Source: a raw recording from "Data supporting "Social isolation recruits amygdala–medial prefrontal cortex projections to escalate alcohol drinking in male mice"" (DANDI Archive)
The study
The authors image neurons of the basolateral amygdala or medial prefrontal cortex in male mice, before or during social isolation, with a head-mounted miniscope, in a cued two-bottle drinking task or a resident-intruder task. It asks how isolation and the amygdala-prefrontal pathway affect drinking and neural responses to alcohol and social contact. In prefrontal recordings, amygdala axon terminals were stimulated optogenetically on some trials or days.

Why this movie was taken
It is one of many recordings, not chosen for what it shows. Freely moving male mouse Cohort13b-M1-1, during isolation, 15% alcohol versus water; a light signals about a minute of bottle access. One-photon imaging of prelimbic cortex through a GRIN lens; GCaMP7f brightens when a neuron is active. Left: background-filtered fluorescence. Right: rise above each pixel's 25th percentile in the clip (a difference, not dF/F). 200 frames, about 0.3 s apart, 0 to 59.7 s, each averaging 6 raw frames; 20 Hz is inferred (10 Hz is stated), so times are uncertain. Cue, stimulation and lick times could not be aligned. Motion and bleaching uncorrected; scale not recorded; view may be rotated or mirrored.

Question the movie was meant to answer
Which prefrontal neurons change activity during a cued drinking session, when and where in the field?

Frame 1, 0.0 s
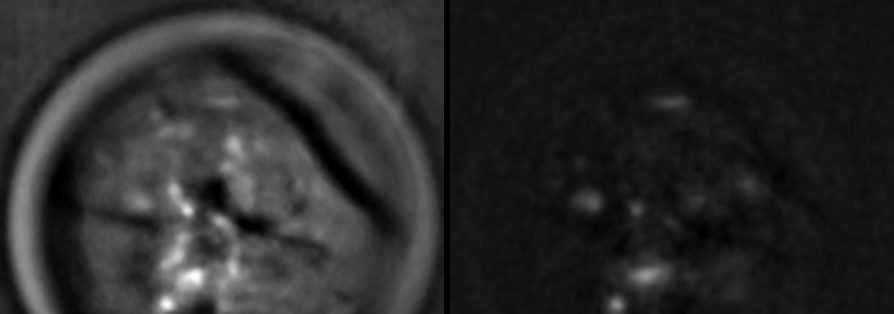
Prelimbic neurons are being watched through a GRIN lens in a mouse living in social isolation and choosing between alcohol and water. The lens rim encircles the tissue, and the unlit branching tracks crossing it are probably blood vessels, where haemoglobin absorbs light; the broad band near the rim could be a larger vessel or a tissue fold. When a neuron fires, calcium enters through voltage-gated channels, binds GCaMP7f and brightens it; the signal then fades over roughly a second as calcium is pumped out, so each flash reports a burst of spikes, smoothed. From other work, prelimbic cells receive amygdala input carrying emotional value and help steer reward seeking. The question is which of these cells change activity during cued drinking.

Activity is already sparse and uneven at the start. A handful of cells sit above their own low baseline, most strongly an elongated source below the vessel branch point and a compact neighbour, with weaker ones on both sides of the vessels and one near the rim. Much of the bright cluster around the vessels barely registers in the rise view, so its brightness is probably mostly resting fluorescence, from strong expression or in-focus position, rather than current firing. Whether the mouse is drinking cannot be told from this frame.

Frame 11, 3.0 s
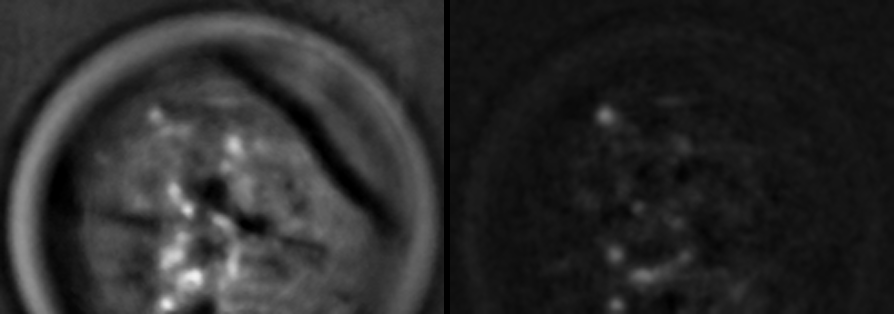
The active set is turning over: the sources bright at the start dim, some strongly and some only partly, and different cells then fire. The cell beside the vessels, opposite the broad dark band, loses most of its signal over about two seconds. Its firing may have tapered off, or calcium may have cleared slowly after an earlier burst; fluorescence alone cannot separate these. The elongated source weakens by nearly half and its compact neighbour by under a third, so neither has fallen silent, but by 1.5 s signal extends from the elongated source to a second spot at its end, probably a neighbouring cell or a process.

Between 2.4 and 3.0 s two compact cells brighten abruptly, one toward the rim and one next to the elongated source. This fast rise after a slow fall fits new spike bursts with calcium entry. A faint rim outline hints at slight movement, which would not readily explain such round, local gains. Their near-coincidence could mean shared input or chance. The streak near the rim, earlier counted as a cell, could instead be a tissue or vessel edge.

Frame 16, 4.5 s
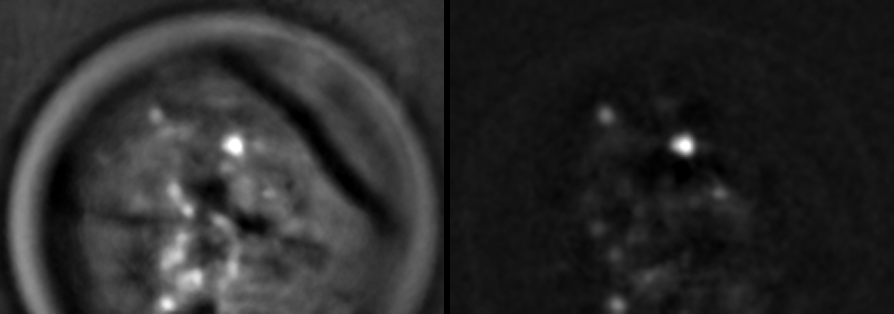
One prelimbic neuron, between the vessel branch point and the broad dark band, enters a strong bout of firing and becomes the brightest active cell so far. Its GCaMP7f signal lifts off by 3.6 s and climbs in every frame to 4.5 s. A single spike would brighten GCaMP7f much faster, so this neuron is probably still spiking, with calcium entering faster than pumps clear it. It was already visible at rest, so high resting fluorescence does not mean a silent or unhealthy cell. The dark patch beside it is probably a background-filter effect, not inhibition of neighbours.

A smaller cell nearer the dark band fires earlier, appearing at 3.3 s, peaking near 3.6 s and then fading slowly. The rimward cell also peaks near 3.3 s and declines, while the elongated source weakens further. These staggered, opposite changes argue against whole-field movement and suggest that the cells follow separate inputs, though nothing here links them to cue or drinking.

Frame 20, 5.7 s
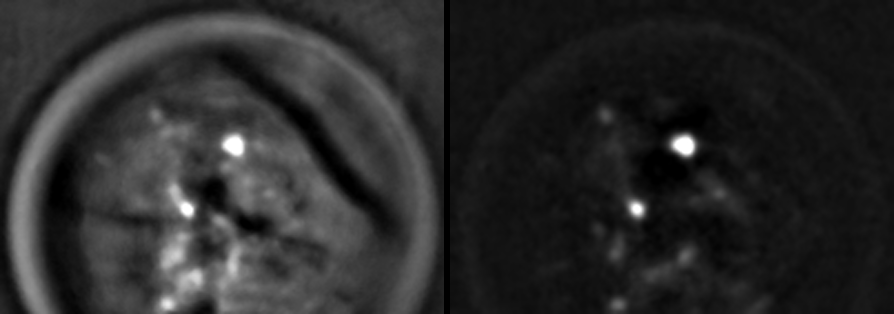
A second prelimbic neuron, at the edge of the vessel branch point, begins a strong bout of firing while the first keeps going. It is near its baseline at 4.8 s, lifts off by 5.1 s, is intense by 5.4 s and stays so at 5.7 s, a rise that fits a burst of spikes rather than a slow drift. It was visible at rest, so this is probably a known cell changing its firing. The faint streak leading from it could be its dendrite or out-of-focus neighbouring tissue.

The first neuron has now stayed bright for over a second, which GCaMP7f decay alone would not produce, so spiking probably continues. The rimward cell keeps fading, and a weaker source below the branch point brightens by 5.7 s. A faint rim outline again suggests slight movement, too small to explain these local gains. The two strong cells overlap but start over a second apart, so a single shared trigger is not required.

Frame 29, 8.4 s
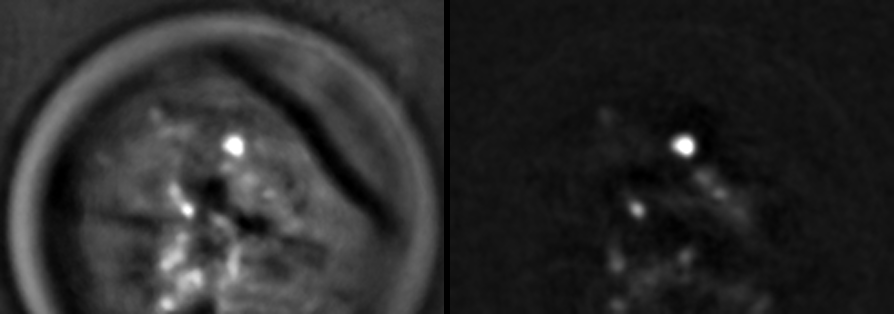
The two strongly active prelimbic neurons now part ways: the first sustains its bout while the second winds down. The first remains intense through 8.4 s, about four seconds in all, so repeated spiking probably keeps calcium entering. Its centre is clipped at full brightness, but its unclipped margin holds steady to about 7.5 s and then falls by roughly a fifth, so its firing is probably beginning to ease. The second dims from 5.7 to 8.4 s, to a little over half, with a brief pause around 7.2 s; tapering firing or slow calcium clearance after a dense burst could each produce that.

Weaker activity also shifts. A patchy row between the first neuron and the dark band strengthens by 6.6 s, and its far end brightens around 7.2 to 7.8 s before fading. Such lags are too slow for a signal running along one dendrite, so these are probably separate, partly out-of-focus cells or neuropil. The source below the branch point fades after about 6.6 s.

The dark patch beside the first neuron nearly vanishes by 6.3 to 6.9 s, before that cell eases, so the filter explanation is less certain than I suggested.

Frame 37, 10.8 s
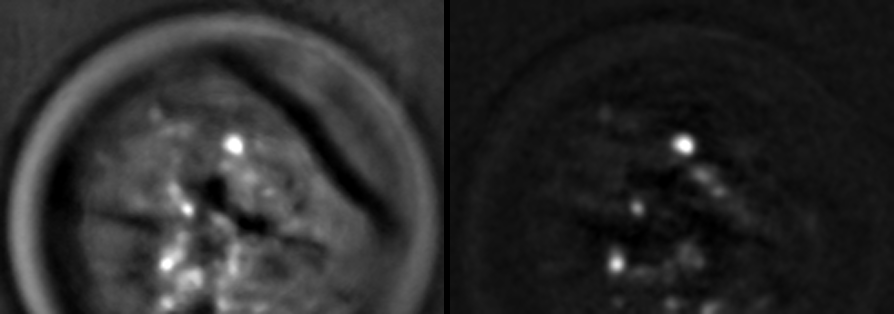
A third prelimbic neuron, in the bright cluster below the vessel branch point, fires a bout while the first eases. Its GCaMP7f signal is faint at 8.4 s, climbs through 8.7 s to an intense peak around 9.0 to 9.6 s, then declines. That rise fits a spike burst over several hundred milliseconds; the partial fade by 10.8 s fits calcium clearance with perhaps some residual firing. As it dims, signal just beside it stands out more, probably a neighbouring cell or process.

The first neuron's centre is still clipped at full brightness, but its bright footprint shrinks through this interval, so its calcium is already falling more than six seconds into the bout. The second does not simply decline: it reaches a low near 9.0 to 9.3 s, then partly recovers by 10.2 s before fading again, which fits a few renewed spikes. One spot in the row toward the dark band brightens at 8.7 to 9.3 s, then weakens, overlapping the third cell's rise; shared input or chance could explain this. The source across the vessels becomes broader by 10.5 s, perhaps defocused cells or neuropil, but vessel-edge and rim shadows suggest slight movement, so this change is less secure.

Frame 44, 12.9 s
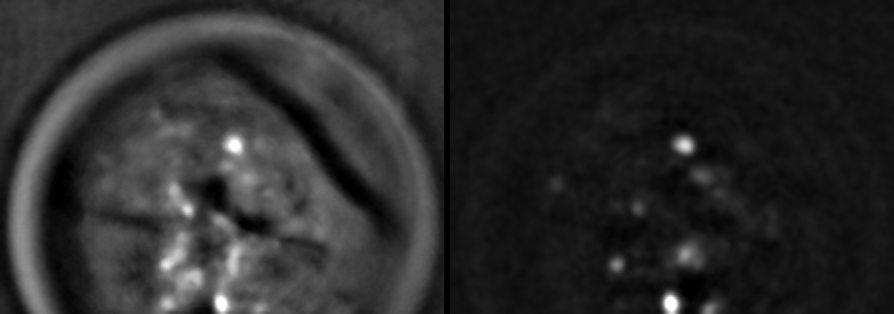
A fourth prelimbic neuron, at the cropped edge of the view below the vessels, starts a strong bout as the earlier ones wind down. Its GCaMP7f signal is moderate at 11.1 s, clear by 11.4 s and intense from 12.0 through 12.9 s, which fits a spike burst followed by continued firing. A smaller source beside it, also cut by the edge, dips by 12.0 s and brightens again by 12.6 s, probably a further cell firing a short burst.

The broad source across the vessels also strengthens, mostly from 12.3 to 12.9 s, and one of its two lobes gains more than the other. That uneven growth, with the vessels nearly still, makes real activity more likely than my earlier caution allowed, probably in at least two blurred cells or in neuropil.

The first neuron drops out of clipping at 12.0 s and continues a decline that began several seconds earlier. The third loses about half its peak signal in under three seconds; the second and the row toward the dark band also weaken. These slow falls could mean tapering spikes or slow calcium clearance after long bouts. Activity is passing between cells, but no link to drinking can be drawn.

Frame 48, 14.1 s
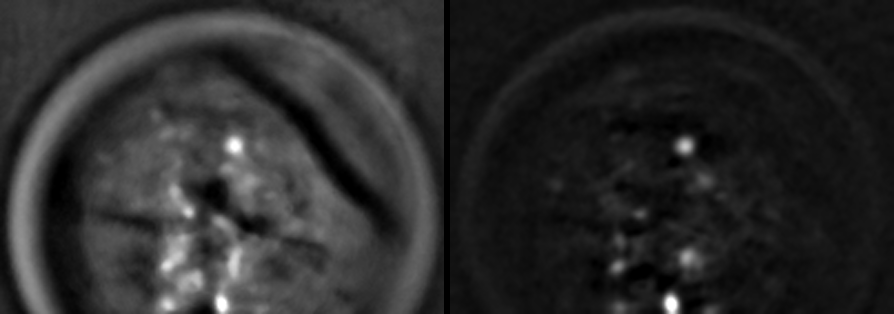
The strongly active prelimbic set mostly holds: the fourth neuron, at the cropped edge, stays intense, so it has probably kept spiking for about two seconds. The first neuron loses about a sixth of its signal in just over a second, more than ten seconds after its bout began. That steady fall could reflect tapering firing or slow calcium clearance after a long bout. A compact source in the bright cluster, probably the third neuron, stays modestly raised, which fits low residual firing.

The broad source across the vessels resolves into two adjoining lobes by 13.5 s, supporting two neighbouring cells over diffuse neuropil, although one cell and a process remain possible.

From 13.8 s the tissue shifts slightly, as the rim outline and paired bright and dark edges show. The sideways displacement is far smaller than a cell, but a focus change may accompany it. The spot emerging near the third neuron at 14.1 s is therefore not secure evidence of firing, nor are the new dark patches evidence of inhibition. A source beside the fourth at the cropped edge also rises from 13.8 s, which could be firing or the same shift. The lobes' small late changes are equally uncertain.

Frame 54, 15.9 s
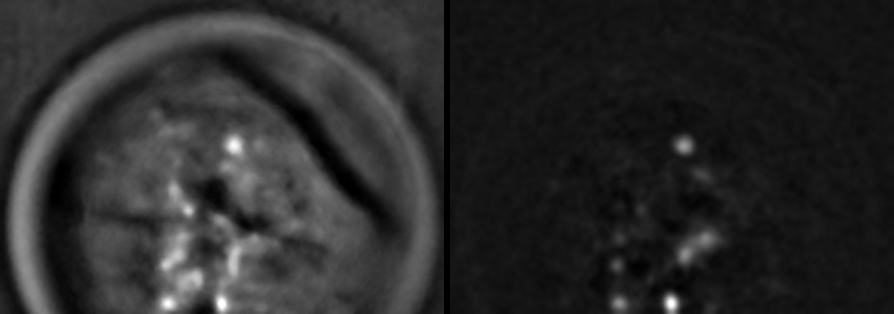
A prelimbic source across the vessels, joined to one already active, brightens abruptly just as the tissue settles. It is only faint at 15.6 s and clear by 15.9 s, while its partner fades slowly from 14.1 s. A fast local gain in one lobe but not the other fits a new spike burst with calcium entry, and strengthens the case for two neurons. The rim outline and many paired dark patches disappear in the same frame, so a return of focus may have added to the gain; the sideways movement alone is too small to explain it.

A neuron at the cropped edge, beside the fourth, climbs in steps, at about 14.4 s and again to a peak at 15.3 to 15.6 s, then loses roughly a fifth when the tissue settles but stays raised. It sits where a compact source was bright at the start, so it is probably a known cell firing again, with the shift adding a little. The fourth remains intense. The first keeps dimming slowly, as does the compact source I linked to the third. The small spot by the branch point fades almost entirely with the outline, supporting movement as its main cause.

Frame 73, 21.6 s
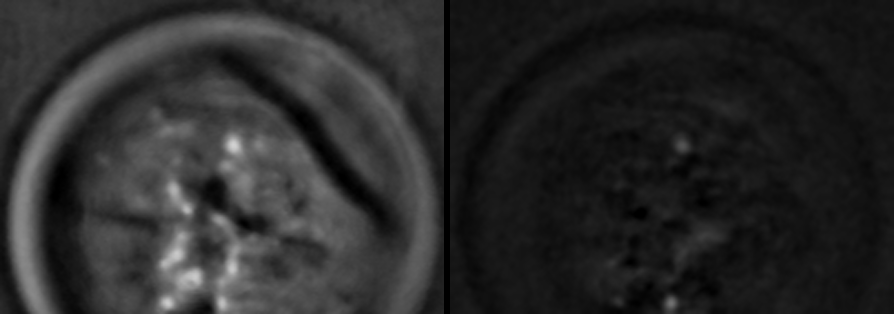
The active prelimbic set is winding down, with no convincing new recruitment over nearly six seconds. The first neuron loses more than half its remaining signal and is only modestly raised by 21.6 s. The fourth, at the cropped edge, loses most of its signal, its neighbour nearly disappears, and the compact source linked to the third is almost gone by 18.6 s.

Across the vessels, the older lobe fades first, to about half by 17.7 to 18.6 s. The lobe that brightened last dips quickly after 16.2 s, partly recovers around 18.6 s and then lingers as the brighter, more diffuse glow. Their differing time courses again favour two cells, with some of the haze probably neuropil or defocused tissue.

Slow fading is now the rule: the first neuron takes about five seconds to lose half its signal and the third took nearly three. In mouse visual cortex, jGCaMP7f fell by half in roughly 0.1 s after a stimulus ended (PMC10060165), so the indicator alone does not set this pace. Tapering spikes, slow calcium clearance after long bouts, or buffering by abundant GCaMP could, and firing may have ended earlier than the fluorescence suggests.

Brief spots at 17.7 s and dark patches at 21.6 s accompany rim outlines. Sideways shift is too small to make the spots, so a focus change or short firing remains possible; the patches are not evidence of inhibition.

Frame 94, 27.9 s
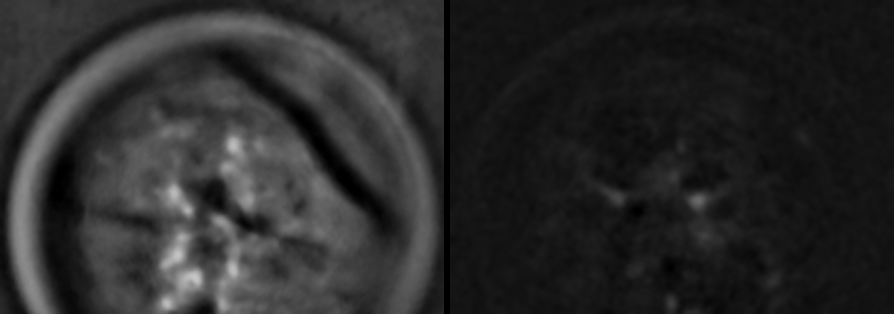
The prelimbic network passes from a fading bout to weak, patchy activity, and then two compact sources brighten on opposite sides of the vessel branch point. The first neuron is almost back to baseline by 25.8 s, some twenty seconds after its bout began; whether late spikes or slow calcium clearance set that tail remains open.

Across the vessels, the lingering glow strengthens again by 24.6 s and 27.0 s, so it is not simply leftover calcium: probably renewed firing in defocused cells or neuropil. Below the first neuron, a similar haze rises around 25.8 s. A small cell toward the dark band is clear at 24.6 s and nearly gone by 27.0 s, as after a short burst.

Of the final pair, one is faintly raised at 27.0 s, while the other appears only at 27.9 s. New spiking is plausible, and their tapered extensions could be dendrites, but vessel edges and a faint rim outline leave movement possible.

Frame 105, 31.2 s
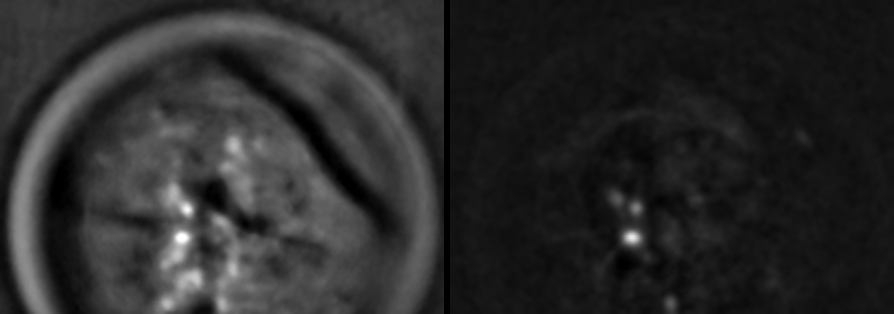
Two neighbouring prelimbic neurons beside the vessels fire in turn, ending the lull. The lower one brightens modestly at 28.5 s and fades to a weak trace by 30.6 s. The upper cell, at the branch point, is dark at 28.5 s, intense by 29.1 s, then dims gradually but stays raised at 31.2 s. It lies exactly where the second neuron fired at 5.1 s, with the same compact outline, so it is probably that neuron firing again after a long silence. The lower cell then surges within about 0.6 s to become the strongest source. Its small first event and large second one fit a few spikes followed by a denser burst. Because the two cells peak at different times, tissue shift alone is a poor explanation, and separate or differently timed inputs are likely.

A source beside the upper cell looks like a tapered streak until 29.4 s, but is a separate spot at 31.2 s, so it is more likely a third cell than the dendrite I suggested. Faint tissue outlines make its return less certain. Level with the lower cell, on the other side of the small vessel gap, a softer source rises from 29.4 s, peaks near 30.0 s and partly fades, fitting a few spikes in another cell. Across the branch point, the earlier source fades slowly.

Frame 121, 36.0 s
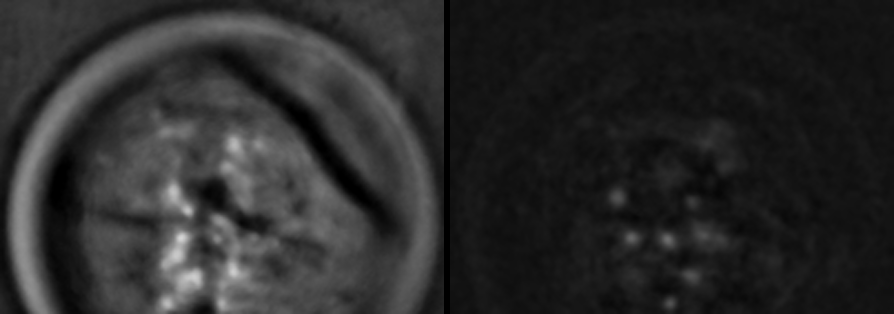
Prelimbic activity spreads from one dominant neuron to several weaker ones on both sides of the vessels. The lower cell, strongest at 31.2 to 31.5 s, dims steadily for over four seconds but is still raised at 36.0 s. Sparse late spiking or slow calcium clearance after a dense burst could each explain that tail. The upper cell fades almost completely by 33.6 s, whereas its neighbour nearly disappears by 35.1 s and then brightens again alone by 36.0 s. Their separation supports the view that these are two cells.

Across the vessels, a compact source near the branch point appears by 34.5 s, strengthens slightly by 35.1 s, then weakens. The source level with the lower cell, weakly raised since about 30 s, strengthens again between 35.1 and 36.0 s, when a further spot emerges below it and nearby haze strengthens, probably from defocused cells or neuropil. These staggered onsets suggest modest spiking driven by partly separate inputs, although a small focus change could add to the final gains. The fourth neuron's site, at the cropped edge, stays weakly raised throughout.

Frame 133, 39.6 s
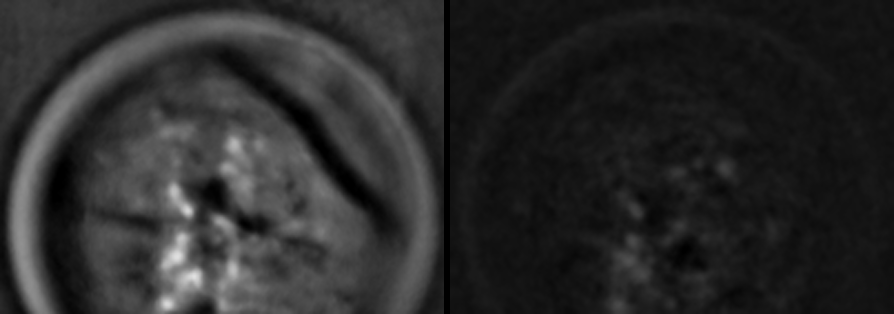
The prelimbic group active at 36.0 s winds down, and weaker signal shifts to the bright cluster beside the vessels. The upper cell's neighbour loses its compact signal by about 38 s. The source across the vessels, level with the lower cell, dims over about two seconds, and the haze beside it also thins. The lower cell stays faintly raised to the end, so its tail now exceeds eight seconds; a few late spikes or slow calcium clearance remain possible.

Below it, close to where the elongated source lay at the start, another source emerges around 37.2 s, stays near its peak from 37.5 to 38.4 s and partly fades by 39.0 s, fitting a modest spike burst. At 39.6 s that part of the cluster brightens more broadly, and a streak and faint spots appear around the branch point. Several cells may be starting to fire, but the rim outline returned at 39.3 s, making movement or a focus change a serious alternative.

The dark patch below the branch point waxes and wanes, nearly filling in around 38.1 to 38.7 s before deepening again by 39.6 s as the rim outline returns. Such fluctuation fits slight focus or filter effects as well as reduced firing there, and does not show synaptic inhibition.

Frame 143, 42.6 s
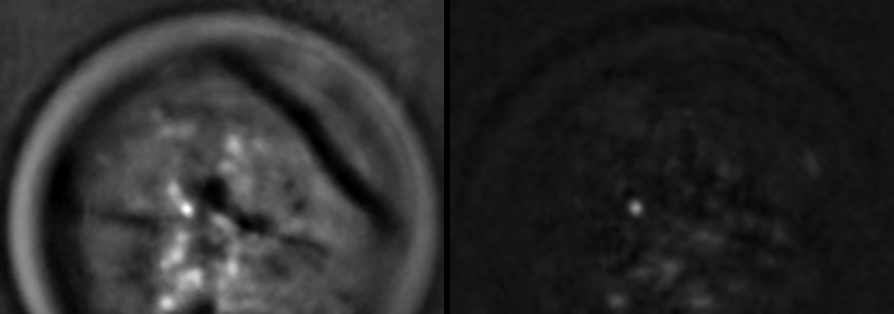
A prelimbic neuron beside the vessel branch point fires a strong burst, rivalling the one at 31.2 s as the clearest since the long bouts ended. At 39.6 s only a weak streak marks the spot; by 40.2 s its GCaMP7f signal is intense, and it then dims smoothly from about 40.5 s to just under half at 42.6 s. That fast rise and slower fall fit a brief spike cluster followed by calcium clearance, perhaps with a few late spikes. The site matches the neuron that fired at 5.1 and 29.1 s almost exactly, so this is probably its third clear burst.

A compact cell at the cropped edge brightens by 40.2 s and fades only partly. It rises with the branch-point neuron to within a frame, so the two may share input, or coincide by chance.

The broad brightening of the cluster thins by 40.5 s as the rim outline disappears, favouring movement or focus over widespread firing. Below the branch point, the dark patch largely fills in and weak haze appears from 41.1 s, possibly neuropil or defocused cells, though renewed tissue outlines leave its cause uncertain.

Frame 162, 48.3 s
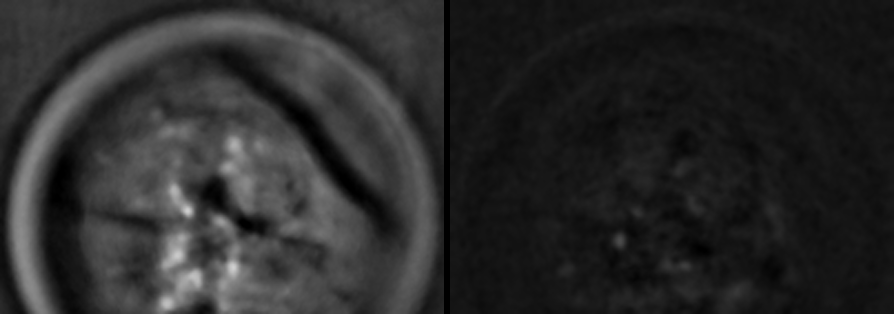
Prelimbic activity falls to a few weak, overlapping events as the neuron that burst at 40.2 s winds down. Its GCaMP7f signal fades smoothly and is barely visible by 48.3 s, about eight seconds after onset. That tail is much longer than expected for a brief spike cluster, so my earlier reading needs either late spikes or slow calcium clearance.

A neighbour lower in the bright cluster follows a different course: it emerges by 44.4 s, sags by 46.2 s, then recovers by 47.4 s and becomes the clearest source in the cluster as the burst neuron dims. This opposite change suggests modest spiking of its own. Across the branch point, another source appears by 45.6 s, when paired bright and dark edges suggest movement, but it strengthens at 46.5 s as those edges soften, making firing more likely; it then fades.

A patchy pair farther down changes shape with the tissue outlines at first, so its early signal is uncertain. At 47.4 to 47.7 s, however, a compact source there jumps from near baseline while the rim outline is quiet, then falls by more than half by 48.6 s. That abrupt, local rise fits a short spike burst.

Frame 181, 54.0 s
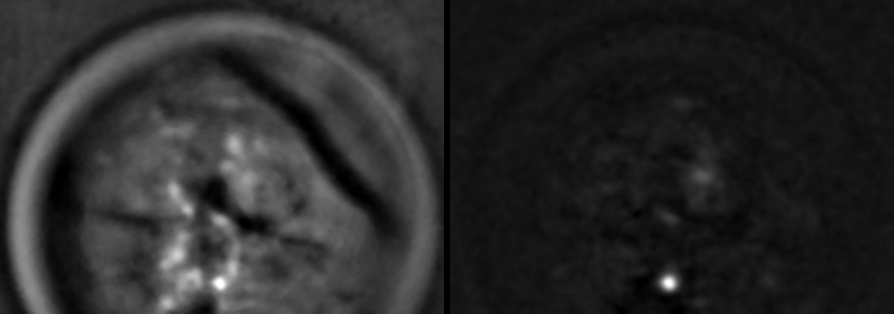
After a near-silent lull, one prelimbic neuron near the cropped edge, below the vessel branch point, enters a strong bout of firing. The weak events of 48.3 s fade almost completely by 51.0 s, when this cell shows only a faint trace. It is intense by 52.2 s and still strong, slightly brighter, at 54.0 s. Roughly two seconds with little decline argues for continued spiking rather than one brief burst. The tissue barely shifts and the gain is compact, so movement is an unlikely cause. The cell is not the fourth neuron: it lies more than a cell's width from that bout's centre, nearer the branch point, and the fourth's site stays dark. This is the first clear firing at its own site, so a previously quiet neuron has joined.

Weaker activity follows elsewhere. A streak beside the branch point appears by 52.2 s and persists, fitting a cell or process. Between the branch point and the broad dark band, a diffuse glow is clear by 53.1 s and gains a more compact core by 54.0 s, probably from a blurred neuron with surrounding cells or neuropil. It lies in the row of sources active after 6 s, so part of that row is probably firing again. The staggered onsets do not require one shared trigger.

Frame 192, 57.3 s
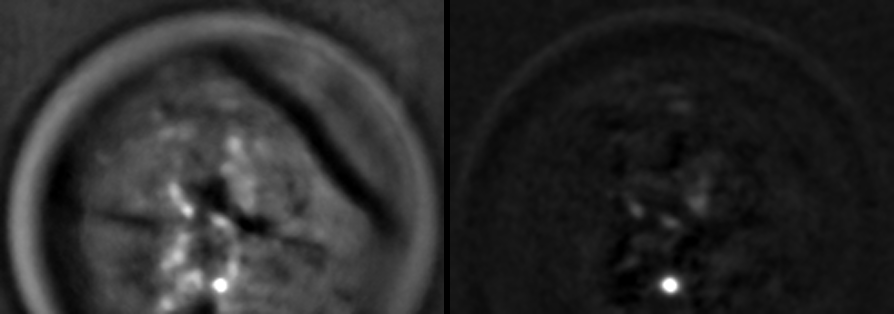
The neuron near the cropped edge fires on, and a second wave of activity recruits cells around the vessel branch point. Its GCaMP7f signal dips modestly by 55.8 to 56.1 s, then climbs to full brightness by 56.7 s, more than four seconds into the bout, so it probably eased and then burst again. The streak beside the branch point dips and recovers with it, so shared input or a small focus change could explain both.

The diffuse glow toward the dark band resolves by 54.6 s into two compact sources, and the one nearer the vessels grows stronger. It is therefore more likely two neighbouring neurons than the single blurred cell I suggested.

Across the branch point, a neuron brightens abruptly between 55.2 and 55.5 s, then falls by more than half over about 1.5 s, as after a short spike burst. It occupies the same site as the bursts at 5.1, 29.1 and 40.2 s, so it is probably the second neuron firing once more. Weak spots beside it are probably processes or other cells. At 57.3 s the returning rim outline and dark patches indicate movement, not inhibition.

